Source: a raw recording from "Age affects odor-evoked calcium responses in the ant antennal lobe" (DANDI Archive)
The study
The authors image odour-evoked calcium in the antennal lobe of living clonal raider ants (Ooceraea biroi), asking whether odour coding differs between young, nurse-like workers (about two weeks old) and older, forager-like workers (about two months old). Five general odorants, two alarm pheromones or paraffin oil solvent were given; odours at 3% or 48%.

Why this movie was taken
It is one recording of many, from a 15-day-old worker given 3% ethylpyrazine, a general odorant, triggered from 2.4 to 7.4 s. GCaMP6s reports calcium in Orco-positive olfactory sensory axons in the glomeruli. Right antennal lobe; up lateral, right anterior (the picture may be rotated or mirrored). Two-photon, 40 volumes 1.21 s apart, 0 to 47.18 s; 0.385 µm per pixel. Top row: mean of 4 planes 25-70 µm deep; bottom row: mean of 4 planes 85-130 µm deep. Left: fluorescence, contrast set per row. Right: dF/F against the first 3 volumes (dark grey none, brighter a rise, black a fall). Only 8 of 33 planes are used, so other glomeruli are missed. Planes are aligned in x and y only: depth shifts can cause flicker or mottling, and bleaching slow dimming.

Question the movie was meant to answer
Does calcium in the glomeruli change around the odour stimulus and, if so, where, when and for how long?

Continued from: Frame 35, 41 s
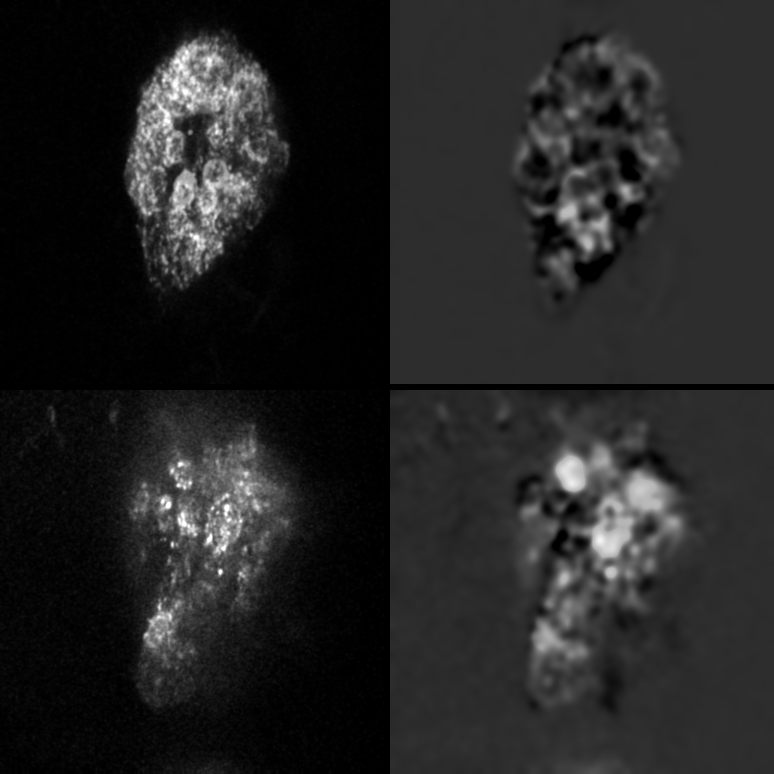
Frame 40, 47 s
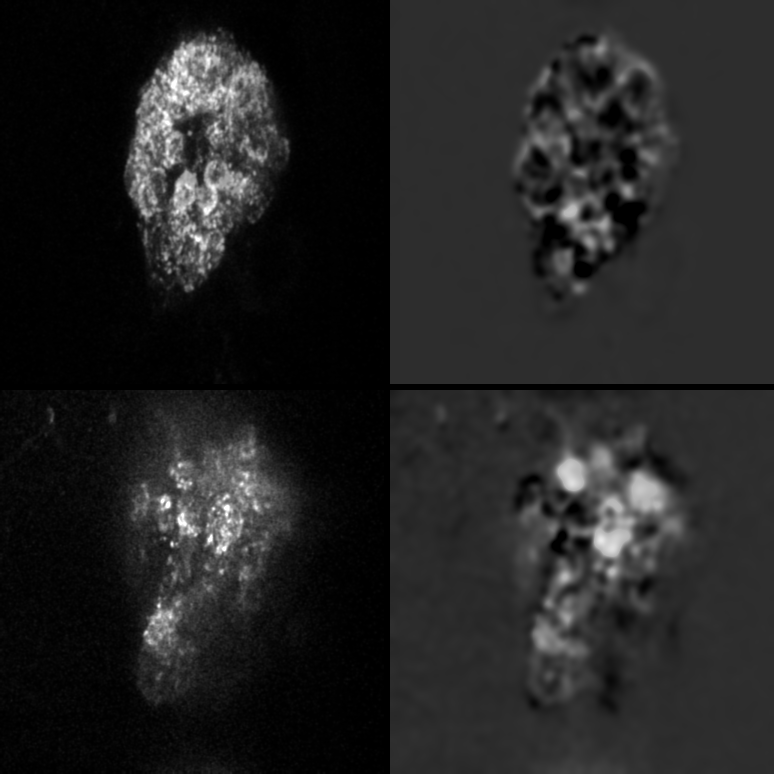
The lobe shifts twice more, then holds almost still from 44 s to the end, nearly 40 s after the trigger ended, with no new calcium rise that stands apart from movement. At 42 s the change is mainly deep: puncta below the oval glomerulus brighten while the discrete deep glomerulus loses part of its gain. By 44 s both depths change, those puncta fade, the discrete glomerulus partly recovers, and superficially a notch of loss cuts into the margin above the tapered end. Opposite changes in neighbouring terminals, followed by redrawn anatomy, suggest tilt or uneven deformation rather than sensory firing.

The compact patch, the oval glomerulus and their neighbour stay bright from 44 to 47 s, with the paired losses still beside them. The lobe therefore probably ends away from its baseline position, although raised calcium in these terminals cannot be excluded.

Overall, ethylpyrazine probably recruited the superficial axons at the anterior margin. Their signal rose during the odour, peaked near 16 s, and is now about 10%, half of what it was in a similar arrangement at 24-28 s. The deep gains cannot be assigned to the odour. A weak or brief response could be hidden by movement, or lie in planes not used here.

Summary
Odorants open receptor-Orco channels in antennal sensory neurons, whose axons carry spikes into glomeruli of the antennal lobe. Calcium enters their terminals, so GCaMP6s reports the lobe's input, not its processed output. At rest (0-2 s), labelled axons outline densely packed superficial glomeruli and sparser deep clusters, including a discrete glomerulus on a thin strand.

The deep tissue shifted between 0 and 1 s, before the odour, and shifted back at 4 s, about 1.2 s after the trigger. From 5-6 s, while the trigger was on, signal rose in superficial axons at the anterior margin of the lobe. Their brightest part reached about 40% at 16 s and fell to about 10% by 47 s. This is probably sensory calcium. Deep gains also built from 5-8 s, but from about 11 s, and strongly at 22, 29, 31, 38 and 41 s, they changed together with glomerular outlines, often at both depths. The lobe was probably moving between a few positions. It came partway back at 38 s, left again by 41 s, and was nearly still from 44 to 47 s, with strong deep gains and paired losses. Movement probably explains most of the deep change.

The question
Yes, probably, in one place. One or a few superficial glomeruli at the anterior margin brighten from 5-6 s, about 2-4 s after the trigger, reach a plateau at 10-17 s and decline slowly. The strongest evidence is at 16 s: the rest of the superficial lobe is almost back in its baseline arrangement and brightness, yet these axons are at their peak. Where similar arrangements recur, the gain has fallen (about 35% at 17-21 s, 22% at 38 s; 22% at 28 s, 10% at 47 s), by more than the lobe-wide dimming. Another trial of this odour in the same ant brightens the same place from 5-6 s. The same ant's ethanol trial and another ant's solvent trial show no such rise during the odour; two other ants given ethylpyrazine show weaker gains near that margin. The exact decay is uncertain, because steps at 22 and 29 s coincide with movement. Deep gains cannot be assigned to the odour: they follow changes in sectioning, and similar ones follow a large movement in the ethanol trial. Weak, brief or unsampled responses remain possible.

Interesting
1. The marginal gain peaks after the trigger ends and outlasts it by tens of seconds. Lingering odour, prolonged firing or slow calcium clearance could explain this. In Drosophila, some odorants leave one receptor firing for minutes after a brief pulse, and certain pyrazines are reported to act similarly on others (PMC4735300). Fairly sure of the response, unsure of its cause. Test: depth-corrected full volumes, a measured odour time course and antennal recordings.

2. The lobe revisits similar arrangements (0 and 4 s; 22 and 29 s; 24-28 and 31 s). Haemolymph pumping or muscle contraction could move it. The odour is not required, because one large deep shift came before the trigger. Fairly sure of movement, unsure of its cause. Test: film the body and antennae during imaging, compare odour, solvent and no-airflow trials, and add a calcium-insensitive label.

3. Several superficial glomeruli have bright rims and dim centres (0, 31 s). Sensory terminals may concentrate in an outer shell, leaving the core to other neurons; in honeybees, axons from one class of antennal sensilla stay mainly in the outer regions of glomeruli (PMC4148592). Moderately sure, because rims change with depth. Test: high-resolution stacks of fixed lobes, co-labelling sensory axons, projection neurons and synapses.

